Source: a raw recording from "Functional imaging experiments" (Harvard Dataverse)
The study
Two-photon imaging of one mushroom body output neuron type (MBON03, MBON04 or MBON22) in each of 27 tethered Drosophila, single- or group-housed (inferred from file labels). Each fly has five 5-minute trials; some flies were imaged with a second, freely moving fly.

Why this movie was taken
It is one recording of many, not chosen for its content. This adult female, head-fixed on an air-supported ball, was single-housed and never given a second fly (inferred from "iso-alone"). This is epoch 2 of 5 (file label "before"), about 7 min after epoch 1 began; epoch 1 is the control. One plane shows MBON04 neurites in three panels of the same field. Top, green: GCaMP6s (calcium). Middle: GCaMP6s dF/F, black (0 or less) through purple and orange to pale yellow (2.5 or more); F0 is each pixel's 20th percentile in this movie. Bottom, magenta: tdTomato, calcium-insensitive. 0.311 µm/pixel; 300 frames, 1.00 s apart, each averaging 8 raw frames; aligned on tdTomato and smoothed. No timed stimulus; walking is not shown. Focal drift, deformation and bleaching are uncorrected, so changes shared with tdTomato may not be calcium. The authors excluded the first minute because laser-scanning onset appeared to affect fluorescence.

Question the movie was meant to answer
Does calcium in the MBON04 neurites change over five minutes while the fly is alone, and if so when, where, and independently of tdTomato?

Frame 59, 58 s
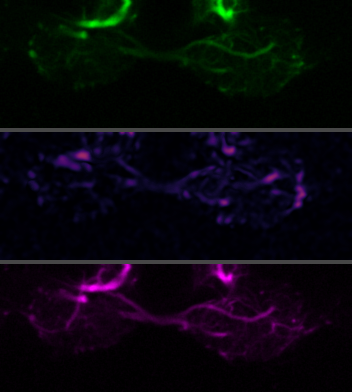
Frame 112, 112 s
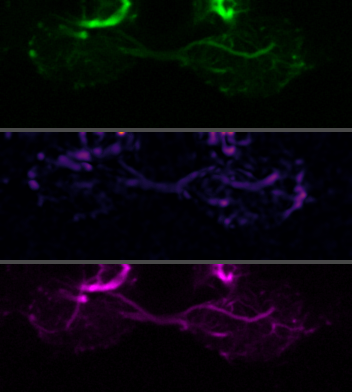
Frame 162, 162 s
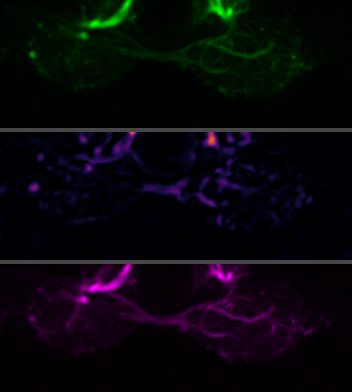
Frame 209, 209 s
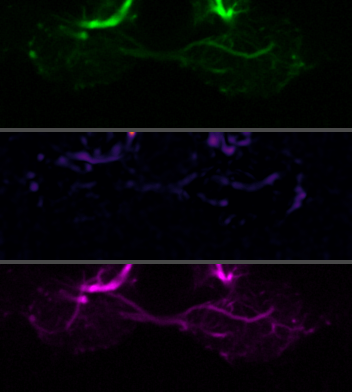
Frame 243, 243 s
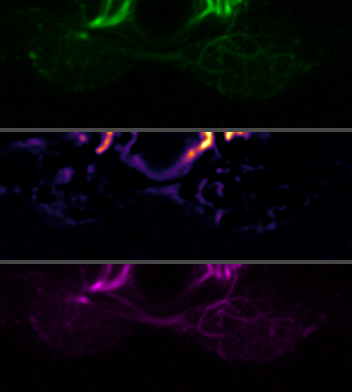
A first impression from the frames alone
The brain switches between two held positions about every six seconds for over three minutes. Frames: the kymograph shows roughly sixteen blocks with sharp edges. Each position is held for several seconds, and a full cycle usually takes about 10-14 s. The same structures return each time in GCaMP and tdTomato, so the tissue moves through the plane. Holds and flips are not the smooth oscillation expected of breathing-like motion or drift. Hold lengths vary, with a shorter cycle near 97-104 s, so the timing is not strictly clock-like. Established: adult flies periodically reverse heartbeat direction. Inference: alternating forward and backward pumping could hold head pressure at two levels. A sustained proboscis, gut or neck-muscle contraction is the main alternative. Such motion could also masquerade as slow neural activity in other fly imaging data.

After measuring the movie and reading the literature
A fly's brain flips between two held positions
In one tethered fly the brain tissue flipped between two positions about every six seconds for over three minutes (18 holds at each), and across that fly's five recordings the tissue tended to move less when the recorded memory-centre neuron held more calcium, but what moves the brain was not recorded.

What moves the brain could not be tested: no heart, abdomen, proboscis or walking record matches these images, and all five movies are one fly.

What is seen is firm. The calcium-insensitive tdTomato switches between two image patterns during frames 31-243, and GCaMP follows it (r = -0.997). There are 18 holds at each level, about 6 s each, in 12-s cycles with CV 0.14; 12-16% of frames lie in the middle, against 33% for a sine. Different neurites come into focus in the two states, so tissue moves through the plane. Rigid alignment could not make that. One-second averaging is unlikely to create repeated sharp holds, but it hides single heartbeats and could turn faster switching into the intermediate position seen in quiet periods. A single plane does not give true depth. The reading is not perfectly two-level: amplitude grows at first, and a third, blurred excursion recurs.

The clear held form recurs in 1 of the 4 other movies (epoch 3); epoch 1 is weaker, epoch 5 faster, epoch 4 irregular.

A relation the reader did not note is that movement is larger when the neuron's calcium ratio is lower. In independently cut 15-s blocks the correlation is negative in 5 of 5 epochs (-0.59 to -0.79), and at matched image position the ratio is lower with high movement in 5 of 5, though by only 0.02-0.04 in three of them. In this movie switching stops just as calcium rises across both lobes while tdTomato barely changes. But that is the clearest single event. Over 15 calcium rises movement was lower afterwards in 11, at least halved in 5, and rose in 3 of 4 in epoch 4; after 7 falls it grew in 5. Epoch 5 keeps its rhythm at high calcium. I found the relation after looking, and walking or arousal could drive both. It is a loose association in one fly, not a switch.

For the mover, heartbeat reversal and a muscle or gut contraction are equally likely. Mosquito hearts alternate 3.96 s forward and 2.30 s backward: seconds-long, but less even than here. Imaging protocols blame muscle 16 and the proboscis for throbbing and z-motion. The papers on Drosophila heartbeat reversal were not available to me, and the source paper was not found. Body-driven brain motion is known; the held levels, their timing and the loose relation to calcium are what I did not find in print.

Practical reading: the blocks in this movie's dF/F panel are movement; the field-wide rise at 243 s is mainly calcium.

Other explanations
1. Proboscis, muscle-16, pharynx or gut contraction held for seconds (about 35%, equal to heartbeat). For: protocols name muscle 16 and proboscis extension as causes of throbbing and z-motion. Against: two sustained levels at about 50% duty for 200 s need long repeated contractions; none filmed. 2. Abdominal or tracheal pumping, alone or tied to the heart (about 18%). For: in mosquitoes abdominal contraction is locked to heartbeat direction. Against: untested here. 3. Stage, objective or scanner motion (about 9%). Against: cycle varies among epochs and movement tracks calcium. No fixed-sample control, so not excluded. 4. Registration jumping between two solutions (about 3%). Against: a rigid shift cannot change which neurites are in focus. 5. Calcium oscillation: rejected; it is in tdTomato alone, and green/tdTomato differs little between the states (0.553 against 0.574). 6. Averaging: the quiet position could be faster alternation blurred within 1-s frames. Not excluded: a 0.39/0.65 mix of the two states explains R2 0.96 of the quiet mean; only 5% of bright pixels exceed both states. 7. Movement and calcium both driven by walking or arousal, with no direct link. Not excluded; walking not available.

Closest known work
Nearest opened: PMC12648594 (opened), a fly brain imaging protocol: the brain throbs when attached muscles twitch; remedy, cut muscle 16 and glue the proboscis. Same: body-driven brain and z motion in a head-fixed fly. Differs: in the passages read, no held levels, timing or relation to neural activity; these are what is left as new. PMC13186001 (opened): intermittent z-motion, sometimes coupled to proboscis or muscle movement; same differences. PMC8846588 (opened): proboscis glued to reduce head motion; 1.3 um average motion in walking flies through intact cuticle; no two-level rhythm in the passages read. PMC2944847 (opened): mosquito heartbeat periods 3.96 s forward and 2.30 s backward, 19.2 reversals per minute; same: alternating periods of seconds; differs: species, no brain. It cites Wasserthal 2007 on Drosophila periodic heartbeat reversal (reference title seen only). Dulcis and Levine 2005 (PMC6725498), retrograde heartbeat in adult Drosophila: tried, not in the open collection; reference title seen in PMC10130661 (opened). PMC10103069 (opened): retinal muscles; a remote lead. PMC8623483 (opened): no match for reversal.

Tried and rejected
Calcium oscillation: rejected, same in tdTomato. Smooth sinusoidal motion: not supported in epoch 2. Tight on-off coupling to calcium, claimed in my first draft: rejected, since only 5 of 15 rises halved the movement and 3 of 4 in epoch 4 went the other way. Heart-rate blur in one state: no sharpness difference; next-frame correlation slightly lower in the down state (0.964 against 0.977), too small to use. Recovering rigid shift from mirrored edges: failed. Patch shifts between states were inconsistent (-2.35 to +3 px) and confounded by different structures being in focus. Lead or lag of movement versus calcium: broad peak at -4 to 0 s with symmetric windows, so no causal order. Earlier windowed correlations (-0.71, -0.90, -0.92, -0.43, -0.43; circular-shift p 0.06 in epoch 4, 0.03 in epoch 5) used overlapping windows; a check blocks replace them. Epoch 4 includes a different focal position at about 140-170 s. Behaviour movie not available.

